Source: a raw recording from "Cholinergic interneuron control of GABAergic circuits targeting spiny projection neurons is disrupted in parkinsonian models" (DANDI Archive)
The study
Cholinergic interneurons release acetylcholine in the striatum, where it acts on GABAergic interneurons that regulate spiny projection neurons. The authors compare this circuit in control mice and Parkinson's disease models.

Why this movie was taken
It is one of many repeated trials, in many fields and mice, collected to measure electrically evoked acetylcholine release in both groups. This is a control male C57BL/6 mouse (mouse 2, slice 1, field 3, trial 1); drug condition for this trial is not given. A live 280 µm sagittal slice is imaged by two-photon at 920 nm. GRAB-ACh3.0, a membrane sensor, brightens when it binds extracellular acetylcholine. Left: fluorescence, fixed contrast. Right: dF/F against the 3 s before the pulse, -20% (black) to +150% (white). The field is a 50 µm disc; corners and central dot are unscanned. There are 177 frames, about 51 ms apart, from 0 to 9.042 s. A single electrical pulse from a bipolar electrode outside the field is logged at 4.95 s. Frames are smoothed in space and over 3 frames in time, blurring onset; photon noise flickers, and motion and bleaching are uncorrected.

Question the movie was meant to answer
Does the acetylcholine signal in this field change around a single pulse, and if so when, where, by how much and for how long?

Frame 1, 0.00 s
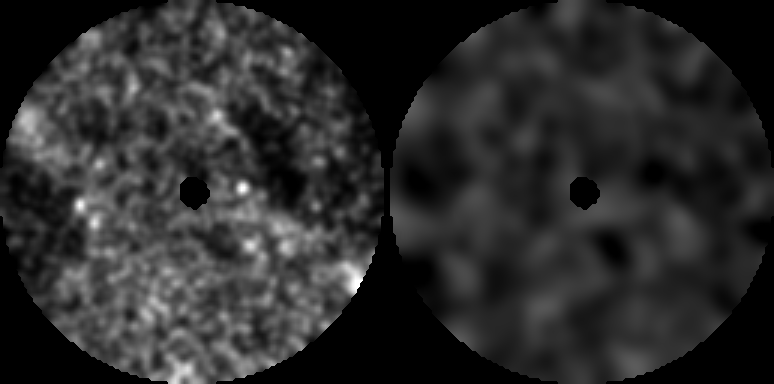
The striatal slice is at rest, with its cholinergic interneurons not yet driven by the electrode. These neurons are only about 1-2% of striatal cells, but their axons branch so densely that a 50 µm field like this one probably holds many release sites and perhaps no cholinergic cell body. In slices they usually fire spontaneously at a few hertz. Each spike can release acetylcholine, which acts on nicotinic receptors of GABAergic interneurons and dopamine axons and on muscarinic receptors of spiny projection neurons, until acetylcholinesterase breaks it down.

GRAB-ACh3.0 sits in the membranes of expressing cells, so the fine, grainy fluorescence marks neuropil packed with thin processes. The darker gaps are probably unlabelled somata, vessels or fibre bundles, and the few bright spots may be sensor-rich processes or aggregates; neither shows where acetylcholine is released. The sensor starts about 7% above the baseline taken just before the pulse, with patches that photon noise can explain. This offset may be sensor not yet bleached by the laser rather than extra transmitter. Tonic acetylcholine may also be present, but it would be hidden in the baseline.

The pulse at 4.95 s should excite cholinergic axons, directly or through other fibres, and test how much acetylcholine they release together and how fast it clears.

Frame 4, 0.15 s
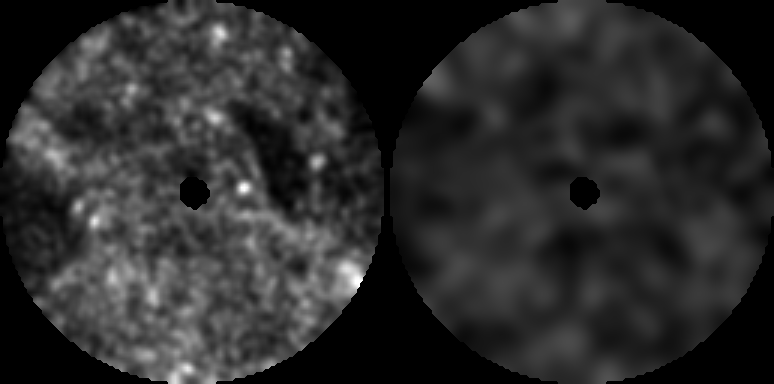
The cholinergic axons release no acetylcholine that can be detected above the noise in these 150 ms. The dF/F patches fade or shift between neighbouring frames without building into a lasting local rise, while the whole field holds steady about 7% above the pre-pulse baseline. Other control fields of this study also begin a few percent high, so this offset is more probably fresh sensor at the start of illumination than a burst of release. In other slices GRAB-ACh3.0 took 0.9-3.7 s to dim after electrical stimulation [PMC9363114], so a sizeable local release should glow in one place over several frames. The stronger patches at the start are probably photon noise, since the first frame has fewer neighbours to average.

This quiet does not mean that the interneurons are silent. At a few hertz, any one cell might not fire in so short a window, and unsynchronised release from single sites, quickly cut by acetylcholinesterase, could be too small to resolve here. The sensor-bearing neuropil and the dark gaps keep their places, so the tissue is stable enough for comparison with later frames.

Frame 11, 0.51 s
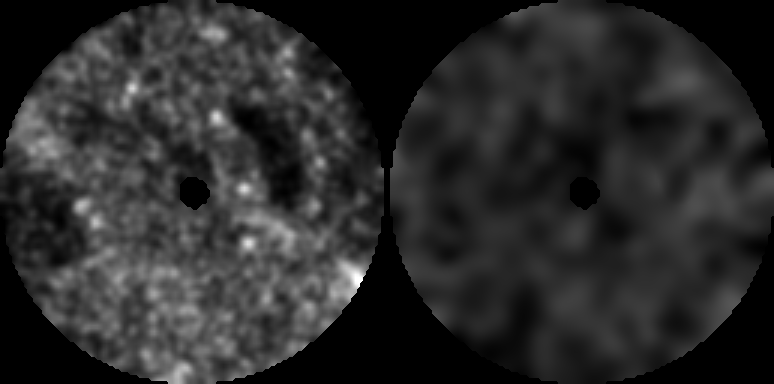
The cholinergic axons still show no resolvable release half a second into the recording, over four seconds before the pulse. The sensor reads about 6% above its pre-pulse level in bright and dim, central and outer neuropil alike, as an early bleaching offset would; a uniform fall in tonic acetylcholine cannot be excluded. The clearest local candidate is a faint arc of higher dF/F beside the elongated dark gap at 0.41-0.51 s, but it changes shape from frame to frame, is no stronger than patches elsewhere, and lasts about as long as the temporal smoothing. It also lies where baseline fluorescence is low, so a few extra photons are the likelier explanation than a local puff of acetylcholine.

A few bright puncta change in the raw fluorescence: one below that gap becomes clearer as its neighbour dims. With no matching rise around them, this probably reflects photon noise or a slight focus shift. Any spontaneous interneuron firing now is either too sparse or too quickly cleared by acetylcholinesterase to register, or is already part of a steady tone within the baseline.

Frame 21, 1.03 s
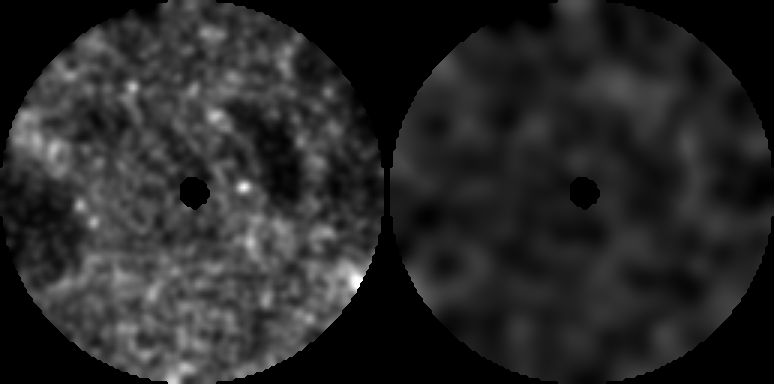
The cholinergic axons still release no acetylcholine that stands out from the noise, now a full second into the rest period. At a few hertz, a typical interneuron would probably have fired several times by now, so this longer quiet says more than the first 150 ms did: ongoing spikes are not producing field-wide, synchronised release large enough to see. Small releases out of step with one another would blend into a steady tone that dF/F cannot show.

The clearest candidate is a thin streak along the inner edge of the elongated dark gap at 0.87-0.92 s. It is gone by 1.03 s, is no stronger than other patches, and spans frames that share smoothing, so it is probably noise rather than release from an axon. The real change is slow and field-wide: the sensor slides from about 6% to 2-3% above the pre-pulse baseline over this half second. Other control fields lose brightness in the same way, so bleaching is the likeliest cause, although a fall in tonic acetylcholine would look similar.

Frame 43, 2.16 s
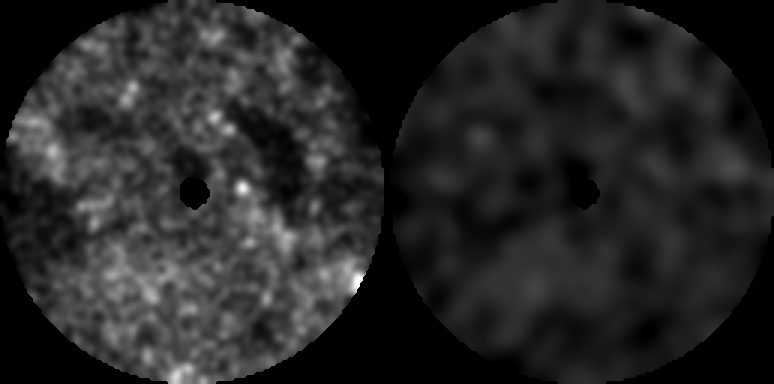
The cholinergic axons remain without resolvable release past two seconds, and GRAB-ACh3.0 shows no sustained local change anywhere in the neuropil. The most suggestive shape is a straight band of slightly higher dF/F at 1.39 s, which resembles a thin process. It is absent at 1.23 and 1.59 s, crosses the elongated dark gap rather than following it, and has no matching fibre in the raw fluorescence. Chance alignment of smoothed photon noise explains it better than acetylcholine released along an axon. The small spot at 2.16 s is no stronger than earlier patches.

The whole field keeps sinking, from about 2-3% above the pre-pulse baseline at 1.03 s to within 1% of it at 2.06 s. Most of the early loss of sensor brightness is therefore over, and what remains is slow. The reference period for dF/F begins at about 1.95 s, so from here until the pulse the average is near zero by construction; a brief rise or a slope would still show.

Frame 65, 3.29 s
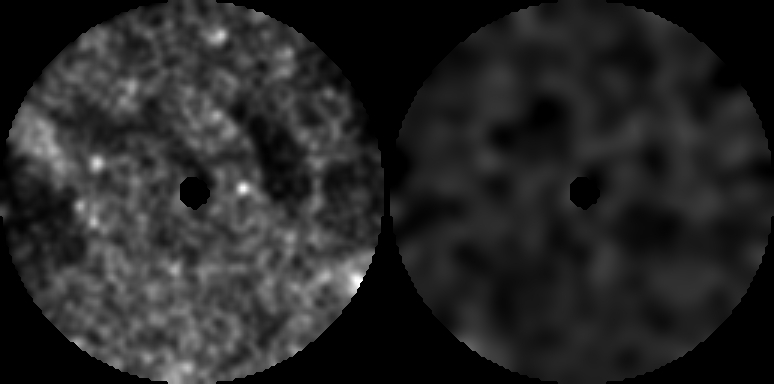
The cholinergic axons still release no resolvable acetylcholine, and GRAB-ACh3.0 stays near baseline across the neuropil past three seconds. The strongest candidates are two small patches of higher dF/F beside and below the elongated dark gap at 2.72 s. Both have gone by 2.93 s, and patches of similar strength appear elsewhere at other times, so photon noise explains them better than local release. One punctum near the large dark area brightens in the raw fluorescence at 3.29 s, but dF/F there is only faintly raised, with no spread into the surrounding neuropil as diffusing transmitter might produce.

The early fall in sensor brightness has flattened, with the field average changing by less than 1% over this interval. Tonic acetylcholine is therefore probably steady on this time scale, with slow bleaching continuing underneath, although opposing drifts could cancel.

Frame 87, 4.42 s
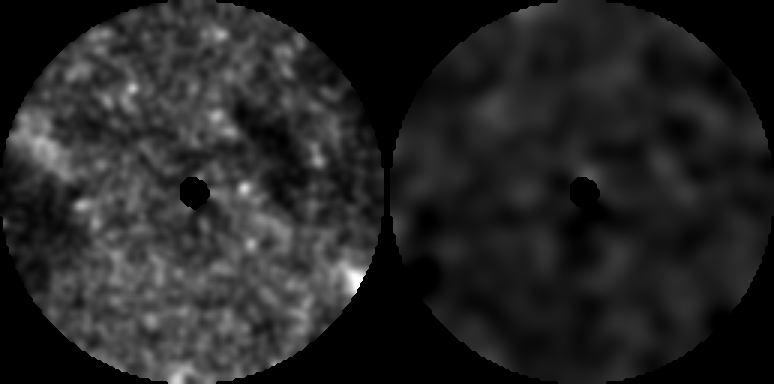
The cholinergic axons still show no resolvable release about half a second before the pulse, and GRAB-ACh3.0 stays close to baseline, sinking by only about 1% over this interval as the slow bleaching trend would predict. The best candidates are a few rounded patches of higher dF/F at 4.06 s, one of them at the edge of the field. All have faded by 4.21 s, faster than this sensor has been seen to dim after stimulation elsewhere [PMC9363114], so photon noise remains the likelier cause. A spot beside the unscanned centre at 3.65 s and again at 4.42 s is absent between, and smoothing has fewer pixels to average there.

The punctum that brightened near the large dark area at 3.29 s is gone by 3.49 s while its neighbours persist, which supports noise or a small focus change over release. Spontaneous firing, if present, therefore leaves a steady background, so a coordinated response to the pulse should stand out as a rise shared across the neuropil and lasting several frames.

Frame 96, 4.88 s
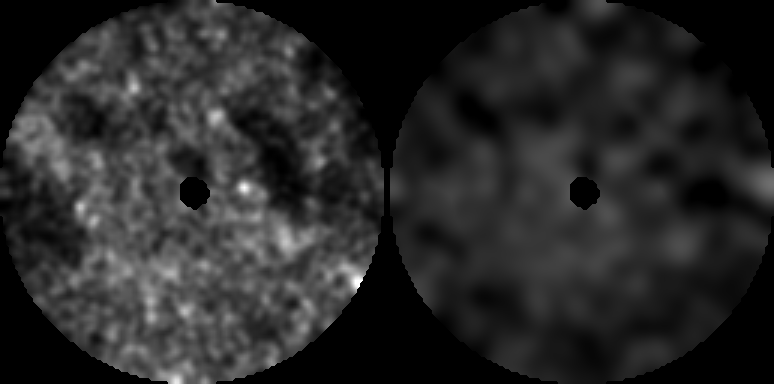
The neuropil may be showing the first trace of evoked acetylcholine, after a quiet stretch to 4.83 s. At 4.88 s, GRAB-ACh3.0 is faintly but broadly brighter around the unscanned centre, about 16% above baseline in the innermost neuropil and fading to nothing at the rim, unlike the small scattered patches before. This label precedes the pulse, but three-frame smoothing mixes in the next frame, at about 4.93 s, whose scan probably spans 4.95 s. Early release from cholinergic axons could therefore leak backward into this image, first where the beam passed after the pulse. A chance fluctuation remains possible until later frames show whether the rise grows.

The tissue itself has not measurably moved: its landmarks stay within about 0.1 µm of their earlier places. The dark spot beside the unscanned centre and the paired bright and dark patches at one edge at 4.83-4.88 s are therefore more probably photon noise over dim tissue than displaced structure. The brighter spot beside the centre flickers from 4.42 to 4.57 s but is gone by 4.73 s without spreading, so it still does not establish spontaneous release.

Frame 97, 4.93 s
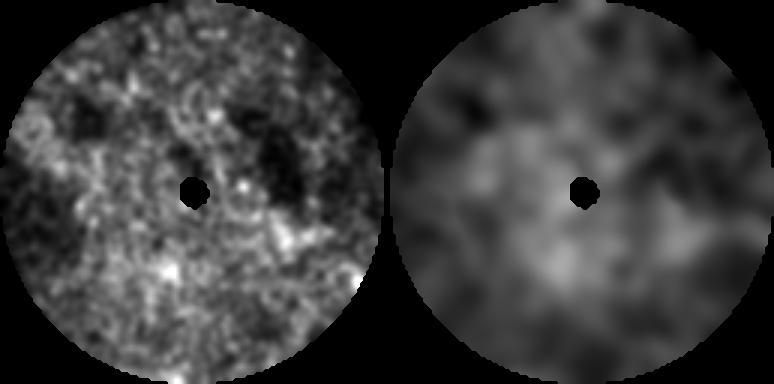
The cholinergic axons are very probably releasing acetylcholine in response to the pulse. The faint rise at 4.88 s has grown into a broad GRAB-ACh3.0 increase, roughly 40-60% through much of the central neuropil and higher in a few patches, and the raw fluorescence brightens too. That growth favours smoothing of early release over a chance fluctuation at 4.88 s. This image also averages frames before and after the pulse, so neither the exact onset nor the full rise can be read from it.

Many axons were probably excited together: spikes opened calcium channels, vesicles fused within milliseconds, and the sensor is still filling. The response is uneven, strongest below the centre and beside the lower end of the elongated dark gap, and weak inside that gap, where little sensor membrane may be present. The patches could mark denser release, but noise contributes. The weaker rim may partly reflect scan timing, if the centre and rim were scanned at different moments around the pulse.

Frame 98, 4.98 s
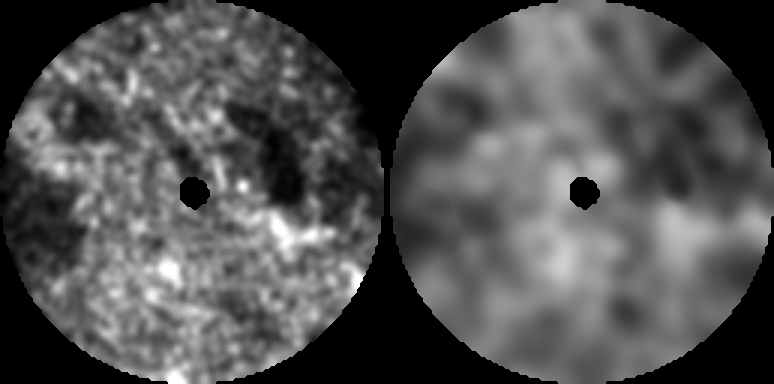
The cholinergic axons have released acetylcholine across most of the field, and GRAB-ACh3.0 is still filling toward the rim. The central neuropil now sits roughly 60-75% above baseline, with patches near or above 100%, the rim at about 40-45% and the whole field at about 50%. The rise appeared at the centre first and reached the rim one frame later, but this is probably not transmitter spreading outward: other control fields brighten in the same centre-first order, as expected if the beam reaches the centre late in each frame, after the pulse. Near-synchronous release from many axon sites remains the likeliest source, since diffusion from one point, cut short by acetylcholinesterase, would probably not cover 50 µm this fast.

The patches below the centre and beside the lower end of the elongated dark gap strengthen in place, so they are more than flicker, although these frames share smoothing. The gap stays low; unresponsive background light, the damping of dim pixels in dF/F, or little local acetylcholine could explain this. This image still includes the frame spanning the pulse, so the peak may lie ahead.

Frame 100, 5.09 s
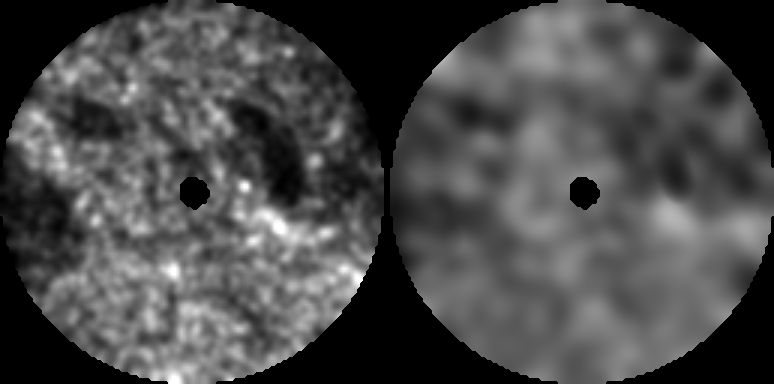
Acetylcholine release has probably ended, and the transmitter is already being cleared. GRAB-ACh3.0 holds near its maximum at 4.98-5.03 s, averaging 54-57% above baseline over the whole field, then dims everywhere by 5.09 s, with the centre near 50% and the field at about 45%. The smoothed peak therefore came within about 100 ms of the pulse. A single volley of spikes opens calcium channels only briefly, so acetylcholinesterase can soon outpace release and acetylcholine leaves the sensor. Clearance itself may be faster than this dimming, which also includes the sensor's unbinding time.

The patch below the centre drops from about 100% to 65%, faster than its surroundings but still above them, so it remains only weak evidence of denser release, while the one beside the lower end of the elongated dark gap holds near 90%. Bleaching does not act this abruptly, and the decline is shared by centre and rim while landmarks move by only about 0.1 µm, so tissue movement is an unlikely cause. The field remains well above baseline.

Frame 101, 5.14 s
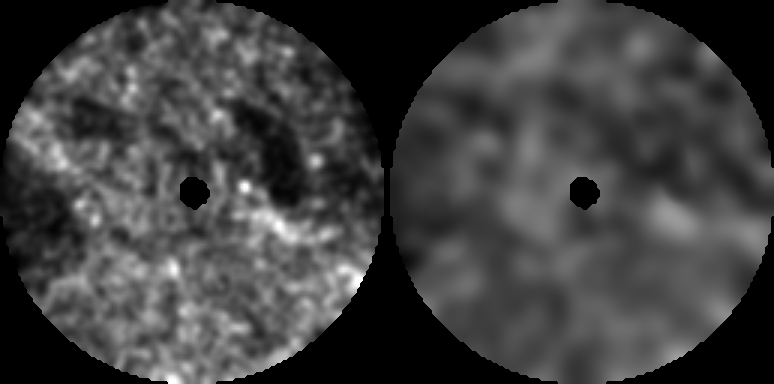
Acetylcholine is still being cleared, and GRAB-ACh3.0 is giving up its bound transmitter across the neuropil. Sensor brightness falls again over these 50 ms, to roughly 30-35% above baseline at centre and rim alike. Because the loss continues from 5.09 s and is shared by many regions, flicker explains it poorly, although the two images share smoothed frames. Acetylcholinesterase is probably breaking down transmitter everywhere at once, with diffusion and sensor unbinding also shaping the decline; there is no sign of a second release.

The dimming is uneven in detail. A bright patch at the upper edge nearly vanishes, so that patch was probably noise. The patch beside the lower end of the elongated dark gap stays near 75%, more than twice the field average. Denser release or slower clearance could sustain it. The tissue has moved sideways by only about 0.1 µm, which at that edge would change brightness by a percent or two, so a sideways shift cannot account for it; a small focus change remains possible.

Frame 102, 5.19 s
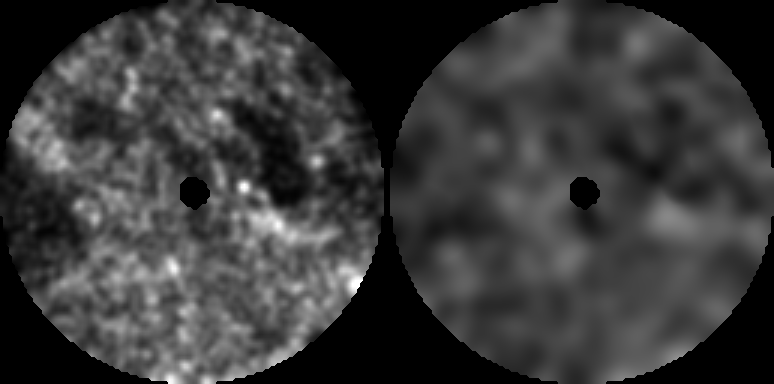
Acetylcholine clearance continues, and GRAB-ACh3.0 dims again to roughly 20-30% above baseline across much of the neuropil. The sensor has lost more than half its peak rise, from about 57% to 24%, within 160 ms of its maximum, while the response fades largely in place. This fits acetylcholinesterase working throughout the tissue rather than transmitter draining toward one side.

This is faster than the 0.9-3.7 s reported for this sensor after stimulation in other slices [PMC9363114], so the brief fading of pre-pulse patches is weaker evidence against spontaneous release than I suggested, although those patches remain indistinguishable from noise.

The patch beside the lower end of the elongated dark gap persists at more than twice its surroundings, falling more slowly than the rest. Neighbouring tissue along the gap reads near or below baseline, but that dim strip fluctuates as widely before the pulse, so the pair is not a sign of displaced structure. Slower local clearance, denser release or a small focus change could each hold the patch up.

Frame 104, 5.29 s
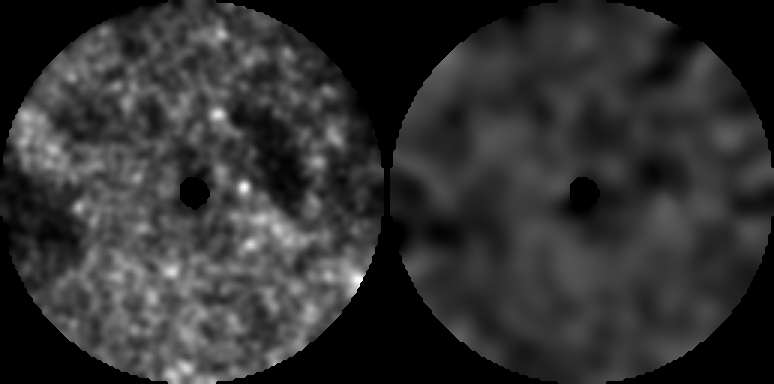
Most of the evoked acetylcholine has probably been cleared by now, and the remaining GRAB-ACh3.0 signal may largely be sensor still unbinding. Much of the neuropil has fallen to roughly 10-20% above baseline, about 350 ms after the pulse. The loss over these 100 ms is smaller than in the preceding 100 ms, as expected when clearance and unbinding act on a shrinking pool. No second rise appears, so there is no evidence that the volley triggered further synchronised release here.

The persistent patch beside the lower end of the elongated dark gap now fades too, to roughly half its height at 5.19 s, as the bright structure beneath it dims. It is therefore a late-fading spot rather than a sustained source, and it still stands at about 35%, more than twice the field average. Its excess is too large for the slight sideways movement of the tissue, so lingering acetylcholine, denser release or a small focus change are the better candidates. Readings below baseline near dim edges of the field probably reflect few photons, not loss of tonic acetylcholine.

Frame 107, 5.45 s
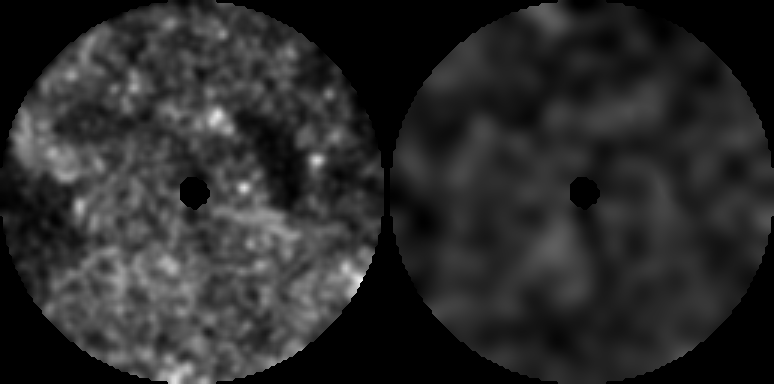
The neuropil has lost most of its evoked acetylcholine signal, and GRAB-ACh3.0 is approaching its pre-pulse level about half a second after the pulse. The field averages about 6% above baseline, with a few patches near 20%, so the residue is becoming hard to separate from noise. The slowing decline still fits one brief release followed by acetylcholinesterase breakdown, diffusion and sensor unbinding.

The late patch beside the lower end of the elongated dark gap has sunk to about 20% and is merging into its surroundings, so whatever delayed it lasted only a few hundred milliseconds. That fits transmitter or sensor occupancy lingering a little longer there, though one trial cannot tell this from a small focus change.

A faint band appears near the gap's upper end at 5.45 s, as a punctum there looks larger and brighter. It is no stronger than pre-pulse patches, so noise or a focus change is likelier than renewed release. Nor do the scattered dark patches establish a post-pulse drop in tonic acetylcholine.

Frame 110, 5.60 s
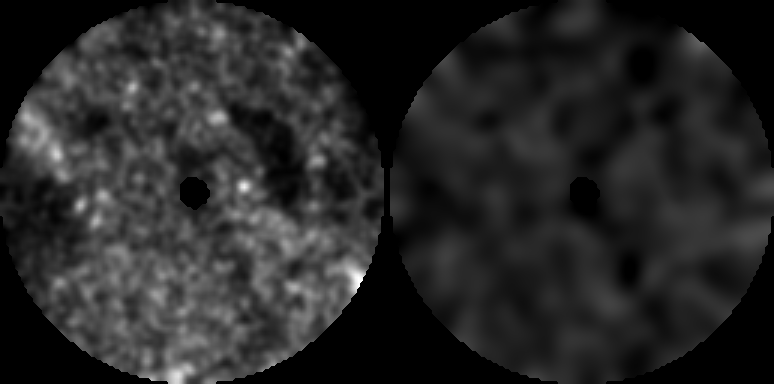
The neuropil has now lost nearly all of its resolvable evoked acetylcholine signal, about 650 ms after the pulse. GRAB-ACh3.0 reads near baseline to roughly 10% above it across most of the field. The last broad patch below the centre, still visible at 5.50 s, breaks up by 5.55-5.60 s, as expected if the remaining sensor is unbinding, though noise now contributes about as much. The faint band near the elongated dark gap's upper end is already gone at 5.50 s, which supports noise or focus over renewed release.

Small pockets below baseline appear at 5.55-5.60 s, including one beside the unscanned centre. In other work, cholinergic interneurons can pause after synchronous activation, partly through muscarinic autoreceptors, which could lower tonic acetylcholine. A pause should probably lower the sensor signal more widely, however, so these isolated pockets more likely reflect photon noise or a slight focus change.

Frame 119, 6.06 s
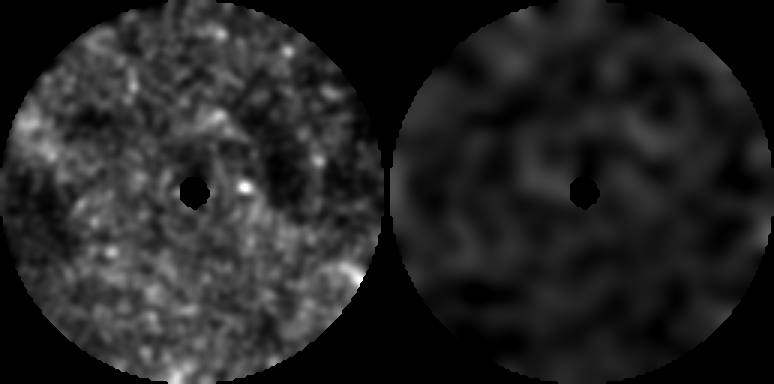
The neuropil has returned to its resting acetylcholine level as far as GRAB-ACh3.0 can show, about 0.7-1.1 s after the pulse. The last faint residue of the evoked rise is gone by about 5.65-5.75 s, and no second field-wide rise follows. Clearance has therefore outlasted the single volley without resolvable further release.

The whole field now reads about 2% below the pre-pulse average, and the lowest part about 5-6% below at 6.06 s. A pause in cholinergic firing could lower tonic acetylcholine this way. However, the field was already sinking by nearly 1% per second before the pulse, and carrying that trend forward predicts about the level seen. Bleaching therefore explains the field-wide offset without a pause, and the deeper local dip may be noise or slight movement.

Curved bands beside the unscanned centre and along the elongated dark gap at 6.06 s are no stronger than pre-pulse patches. The gap's upper outline has also softened as the tissue sits about 0.1 µm from its pre-pulse place, so noise and this slight shift explain them better than local release.

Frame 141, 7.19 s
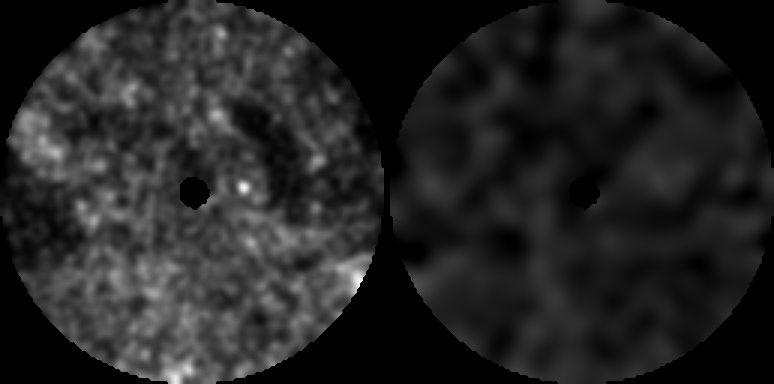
The neuropil stays at its resting acetylcholine level from about 1.1 to 2.2 s after the pulse, with no resolvable further release from the cholinergic axons. GRAB-ACh3.0 wavers about 2-3% below the pre-pulse average over the whole field, in line with the slow bleaching seen since the start, and its faint patches change place between frames; the broad patch over the elongated dark gap at 7.19 s is no stronger than those before the pulse.

The extra dip in the lower field at 6.06 s does not hold: that neuropil rejoins the field average by 6.27 s, sinks to about 5% below baseline near 6.94 s, and recovers by 7.19 s. Such wavering fits noise or small focus changes on top of bleaching better than one sustained pause in cholinergic firing, though a pause of a percent or two could be hidden. The low spot beside the unscanned centre comes and goes, as it did before the pulse, so it is not evidence of a pause. The gap's outline is sharp again from 6.42 s, so its softening was temporary.

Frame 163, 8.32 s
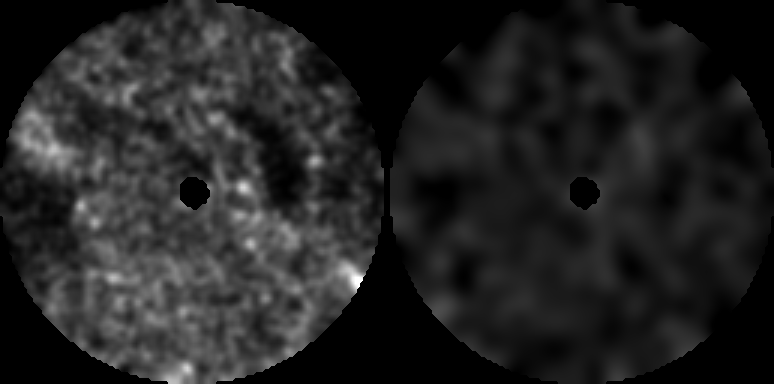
The neuropil holds its resting acetylcholine level from about 2.2 to 3.4 s after the pulse, and the cholinergic axons show no resolvable further release. GRAB-ACh3.0 reads about 3-4% below the pre-pulse average, continuing a decline that began before the pulse, so slight bleaching explains it better than a pulse-induced loss of tonic acetylcholine. In other work, interneurons that pause after synchronous activation often resume firing within about a second, sometimes with a rebound. No field-wide rebound appears here, though unsynchronised firing would be hidden.

The local candidates do not last: the low spot beside the unscanned centre at 7.40 s is gone by 7.55 s, and the faint patches along the elongated dark gap change shape and place. Two puncta beside the large dark area stand out at 7.40-7.55 s, then fade without a matching rise around them. The gap and bright edge clumps remain in place, so a lasting focus shift is unlikely to explain the earlier decline, which supports real acetylcholine clearance.

